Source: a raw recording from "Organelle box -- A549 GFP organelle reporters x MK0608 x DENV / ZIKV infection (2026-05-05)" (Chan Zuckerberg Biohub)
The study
Live human A549 lung adenocarcinoma cells carry one GFP organelle marker and one mCherry virus reporter. Wells combine MK-0608, an inhibitor of viral genome replication, or its solvent DMSO with no infection or infection by dengue (DENV) or Zika virus. Spinning-disk confocal, every 6 h.

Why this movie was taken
It is one of 16 fields of well D3, uninfected cells with 30 µM MK-0608; well D2 is the uninfected DMSO control. Nobody chose it for what it shows. Top left: GFP-G3BP1, a stress granule marker (maximum projection that may not span the cells' whole depth). Top right: label-free phase, one plane. Bottom left: mCherry pAL40, a DENV infection sensor; from general knowledge, such sensors are anchored in the endoplasmic reticulum and enter the nucleus once cut by viral protease. Bottom right: merge, GFP green, mCherry magenta. Four frames: 0, 6, 12, 18 h after the first; time since drug addition is not given. 0.353 µm per pixel. Fluorescence has fixed contrast, gamma 0.7, and can saturate; bleaching, drift and focus are uncorrected. Cells can move, divide or detach unseen between frames.

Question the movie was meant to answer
In uninfected cells with MK-0608, how do G3BP1, the sensor and the cells look over 18 h, and does anything change?

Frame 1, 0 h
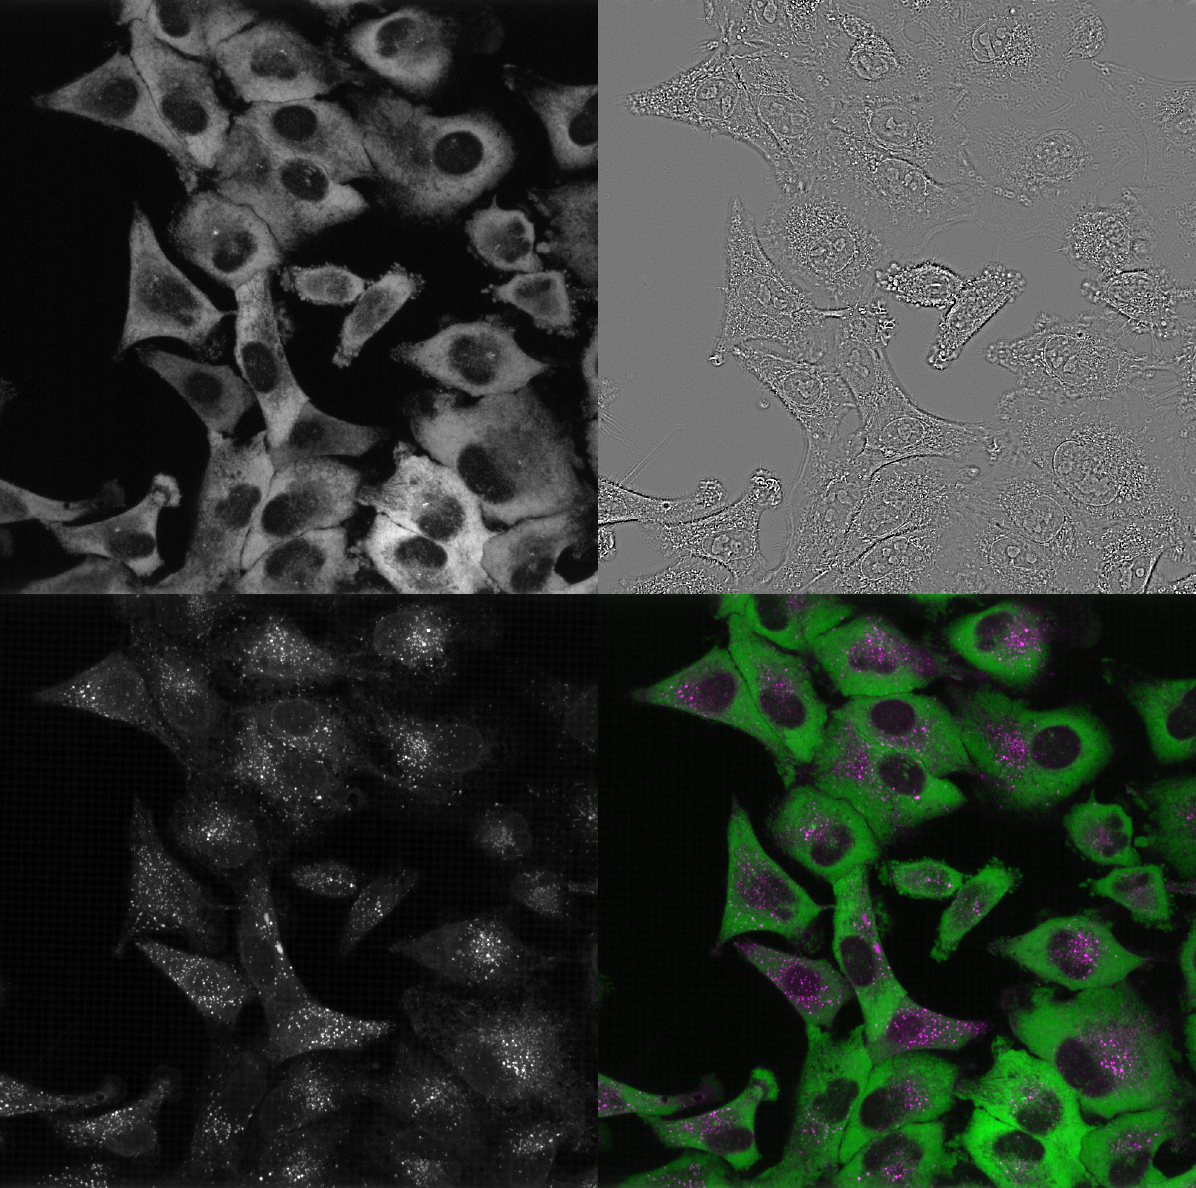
These A549 cells carry two reporters that should stay quiet in health. G3BP1 is an RNA-binding protein that is normally dispersed in the cytosol. When stress stalls translation initiation, typically through eIF2α phosphorylation, released mRNA lets G3BP1 condense into stress granules. The DENV sensor should remain tethered to the ER unless viral protease frees mCherry to enter nuclei, as in a published reporter of this design [PMC9640912]. Without virus, MK-0608, a nucleoside analogue aimed at the viral polymerase, has no intended target, so this well asks whether the drug itself stresses cells or triggers the sensor.

At this first time point the cells look largely unstressed. G3BP1 fills the cytoplasm smoothly and is strongly excluded from nuclei. About a dozen of some 30 cells hold a bright speck or two, usually beside the nucleus, unlike the many granules of a full stress response. Its level differs between neighbours, probably through uneven expression. The sensor does not concentrate in nuclei, but its faint haze there is about four fifths of that in the surrounding cytoplasm, far less exclusion than G3BP1 shows. ER over the nucleus, autofluorescence or a little soluble mCherry could give this baseline. Nuclear rims fit ER, while the brightest signal sits in puncta, often clustered beside the nucleus. These may be lysosomes, where mCherry resists acid quenching [PMC3931630], though no marker tests this.

Most cells are spread, with clear nucleoli, in a subconfluent layer. Most nuclei are oval, but a few are already notched or deeply cleft, so lobing is part of the starting state. Two small, compact cells lying together with ruffled or blebbed edges could be recent daughters, but their division was not seen.

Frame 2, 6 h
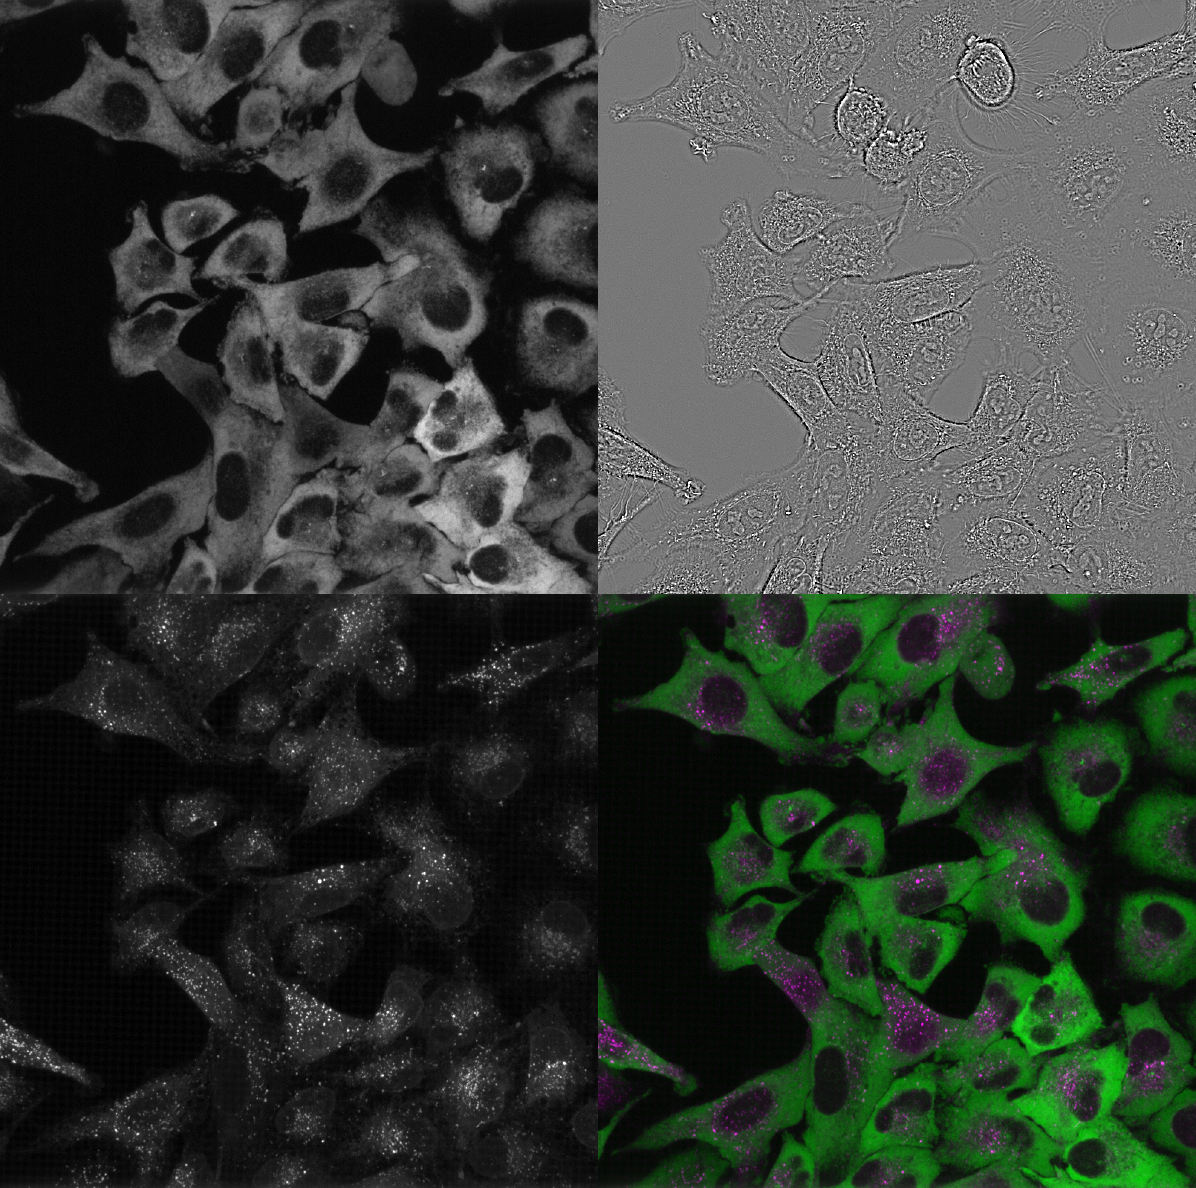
The cells keep moving and probably cycling in the drug, without mounting a visible stress granule response. Near the upper edge, one cell has rounded up on radiating retraction fibres, and its G3BP1 fills the body with no dark nucleus. Rod-like bodies in phase lie near faint G3BP1-poor patches inside it and are probably condensed chromosomes. That fits nuclear envelope breakdown in mitosis, although detachment or death cannot be excluded from one frame. Beside it, two small rounded cells, one with a blebbed margin, may be new daughters. The compact pair from 0 h is no longer recognisable; those cells may have spread, but with so much rearrangement in 6 h they cannot be traced. Roughly 40 cells now occupy the field instead of 30, through division, migration or both, and they cover about 65% of it, up from 59%.

G3BP1 remains smooth in the cytosol, with specks mostly single and perinuclear in a minority of cells, so any stress on translation is too mild to condense it widely. Some nuclei are indented or cleft, including a paired one in a very bright cell. The sensor stays mostly punctate, and its nuclear haze holds at about four fifths of the surrounding cytoplasm, as at 0 h, so nothing suggests new cleavage.

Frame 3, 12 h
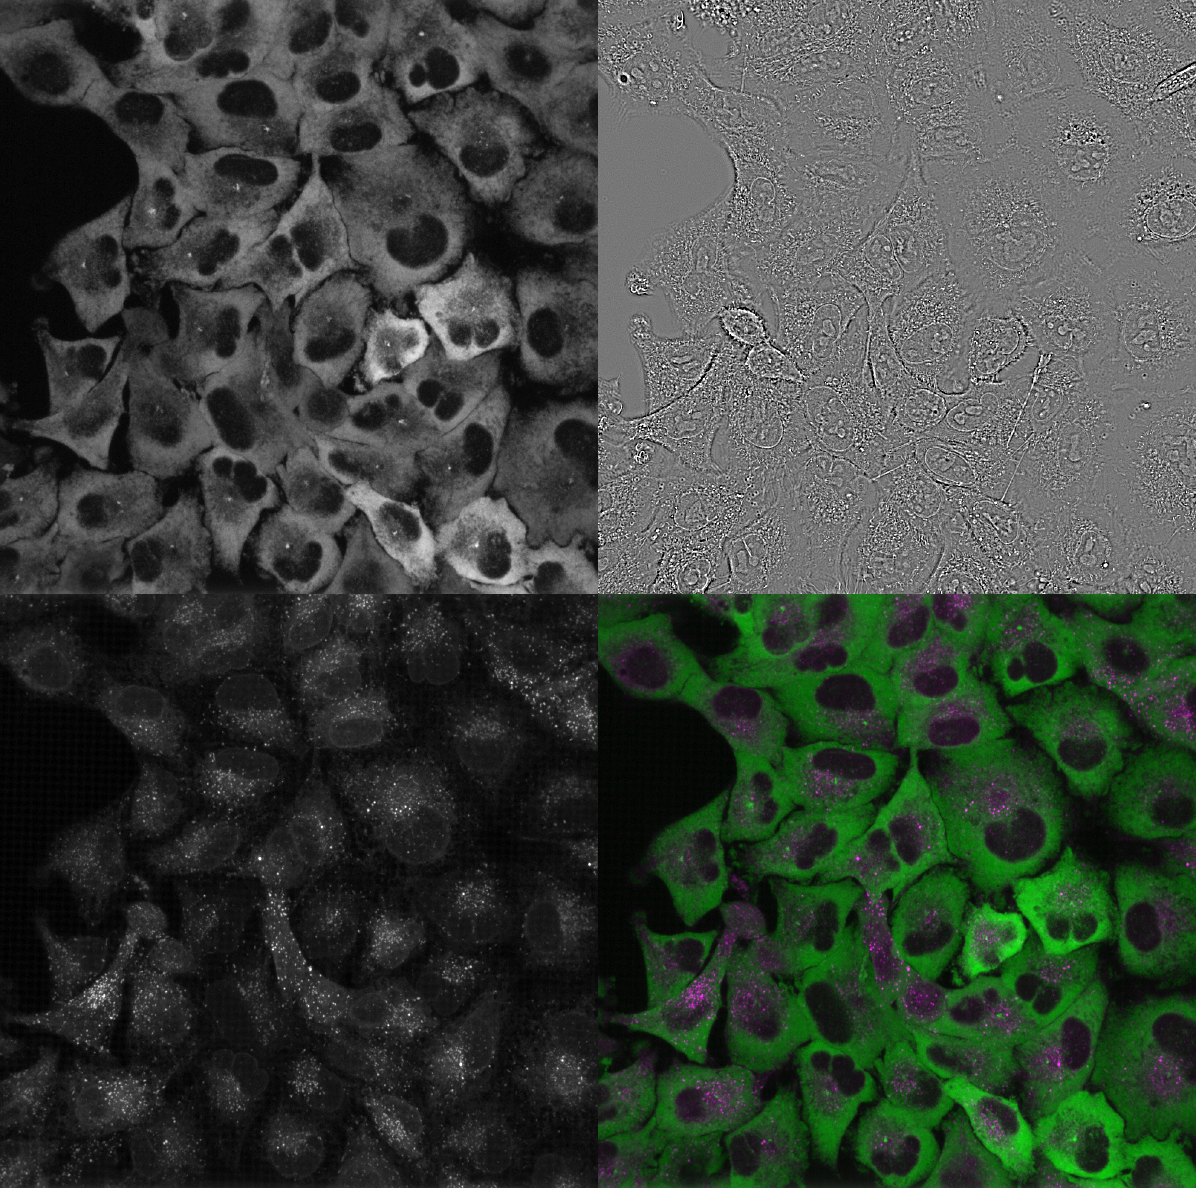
The A549 cells have closed most of the gaps into a nearly continuous sheet, covering about 86% of the field against 65% at 6 h and leaving one large bare area. Migration, spreading and probably division contributed, but the rounded cell from 6 h cannot be traced to daughters. Two compact, rounded cells joined side by side near the bare area may be a newly divided pair.

Nuclear shape has changed more: roughly half of the scorable nuclei now look indented, lobed or split in two, against about a third at 6 h. A very bright cell with paired lobes probably already had them at 6 h. Phase and the sensor's nuclear rims confirm real clefts in several cells, but in others phase keeps an oval outline, so cytoplasm over the nucleus probably bites into the G3BP1 shadow and exaggerates the lobes. Mitotic errors, failed cytokinesis or cytoskeletal pulling on a soft nuclear envelope could make the true clefts. The drug is not needed for them: cells in the DMSO well carry lobed and paired nuclei from 0 h, about half the nuclei in one field and a quarter in another.

G3BP1 stays smooth in the cytosol. More cells show one or two specks, often beside the nucleus or in its indentation, but there are also more cells, so specks are hardly more frequent for the area covered, and DMSO cells carry them too. Their position suggests a centrosomal or Golgi-region deposit rather than scattered stress granules, though no marker tests this. The sensor remains punctate, with nuclear rims visible and nuclear haze unchanged, so cleavage still looks absent.

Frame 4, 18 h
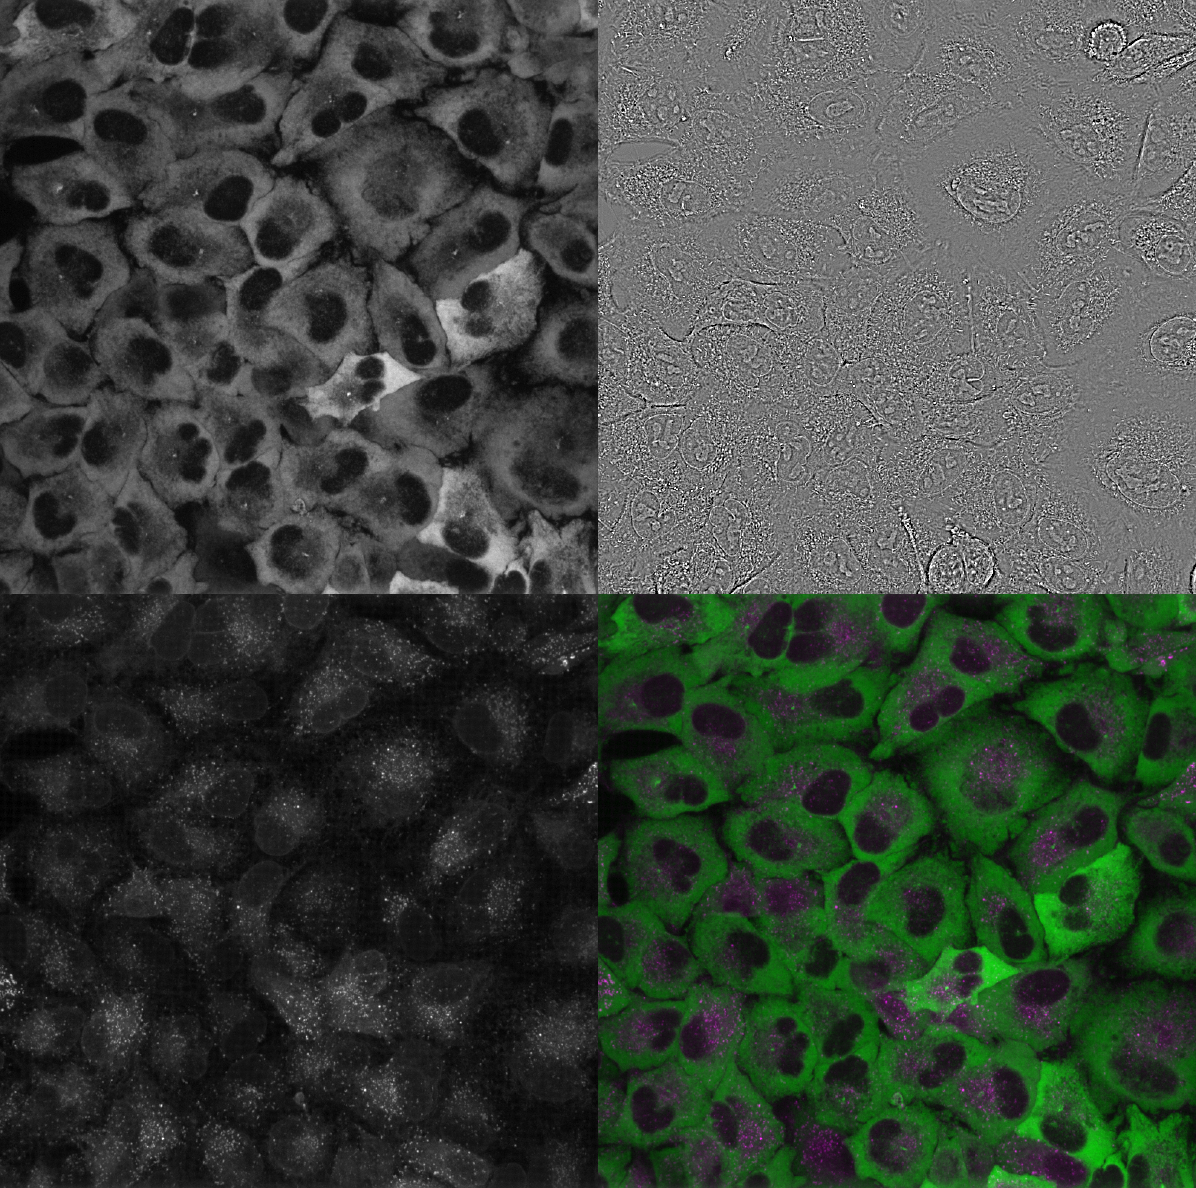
The cells have finished closing the sheet: the large bare area of 12 h is down to a few slits, with about 96% of the field covered, so they still spread and migrate in the drug, and division may add to this. The DMSO fields fill in over the same hours. Two brightly expressing neighbours appear traceable. One keeps its two-lobed nucleus, which weakens a focus artefact and suggests a lasting shape. The other, small and blebbed at 12 h, is now spread, with a paired or deeply cleft nucleus also visible in phase, so blebbing there probably did not mean death. Two compact cells at the field edge share a straight border and each holds its own nucleus, so they are probably recent daughters; another rounded cell could be in mitosis or detaching.

In one very large cell, the nucleus has largely lost its dark G3BP1 contrast, probably because cytoplasm overlies it in the projection; phase still shows a nuclear outline.

G3BP1 remains dispersed, with solitary specks but no scattered granules, and the sensor's nuclear haze is still about four fifths of the surrounding cytoplasm. The brightest sensor puncta are about 40% dimmer than at 0 h while the diffuse sensor haze is not, and G3BP1 is about 15% lower. DMSO cells show the same trends, so crowding, dilution by division, turnover or bleaching are likelier than a drug effect. Over 18 h, neither a stress granule response nor sensor cleavage is evident, and lobed nuclei and specks are no more obvious here than in the DMSO cells.

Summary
G3BP1 stays dispersed in the cytosol unless stalled translation releases mRNA that condenses it into stress granules. The sensor should stay tethered to ER until viral protease frees mCherry to enter nuclei. With no virus, these A549 cells test whether the drug alone disturbs either system.

At 0 h the cells formed a subconfluent layer with smooth cytosolic G3BP1, specks in a minority of cells, mostly oval but some lobed nuclei, and punctate sensor, perhaps lysosomal. By 6 h they had rearranged and more occupied the field; one was rounded on retraction fibres without a G3BP1-dark nucleus, probably in mitosis. By 12 h they formed a nearly continuous sheet, through migration, spreading and probably division, and about half of the scorable nuclei looked indented, lobed or doubled. By 18 h only slits remained, a touching pair looked like recent daughters, and lobed nuclei and specks persisted. Sensor puncta had dimmed by about 40% and G3BP1 by about 15%, as both also did to varying degrees in DMSO fields, but neither reporter changed compartment.

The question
The movie answers largely, for one field. In all four frames G3BP1 is mainly diffuse and cytosolic, without scattered granules. The sensor stays punctate, and its faint nuclear haze holds at about four fifths of the surrounding cytoplasm throughout, as in the DMSO well, so there is no sign of cleavage. Transient granules could be missed at 6 h intervals. The cells change more: coverage rises from about 59% to 96% of the field, showing that the population remains adherent and able to spread, though loss of single cells could go unseen. Lobed nuclei become more common between 6 and 12 h, partly because overlying cytoplasm cuts into the G3BP1 shadow; specks rise little beyond the growing cell number. Three DMSO fields also fill in and show lobed nuclei and specks, from 0 h, so neither feature needs the drug. A small effect of the drug on growth or nuclear shape cannot be excluded, because only one well of each kind was compared.

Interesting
1. Many nuclei are lobed or apparently paired by 12 h, and one bright cell probably keeps its lobes from 6 to 18 h. Mitotic error, failed cytokinesis or cytoskeletal pulling could explain this; in other work perinuclear vimentin deforms nuclei, including in TGFβ-treated A549 cells [PMC11647624]. DMSO cells show the same shapes, so this is probably a trait of the line. I am fairly sure of the clefts that phase also shows, not the cause. Imaging histone, lamin and vimentin every 5–10 min would separate division errors from deformation.

2. Solitary G3BP1 specks often sit beside the nucleus or in its cleft at all times, with or without drug. They could mark a centrosome-region aggregate or autophagic deposit rather than a stress granule. I am moderately sure of the position. Pericentrin, p62 and TIA1 staining, plus cycloheximide to dissolve true granules, would test this.

3. The brightest G3BP1 cells remain largely diffuse, although overexpression alone can drive granule assembly [PMC13036192]. Their level may stay below the condensation threshold. I am fairly sure there are no widespread granules; the G3BP1 image is essentially unsaturated, but granules below its resolution could be missed. Graded arsenite, scored against GFP intensity, would show whether bright cells condense sooner.

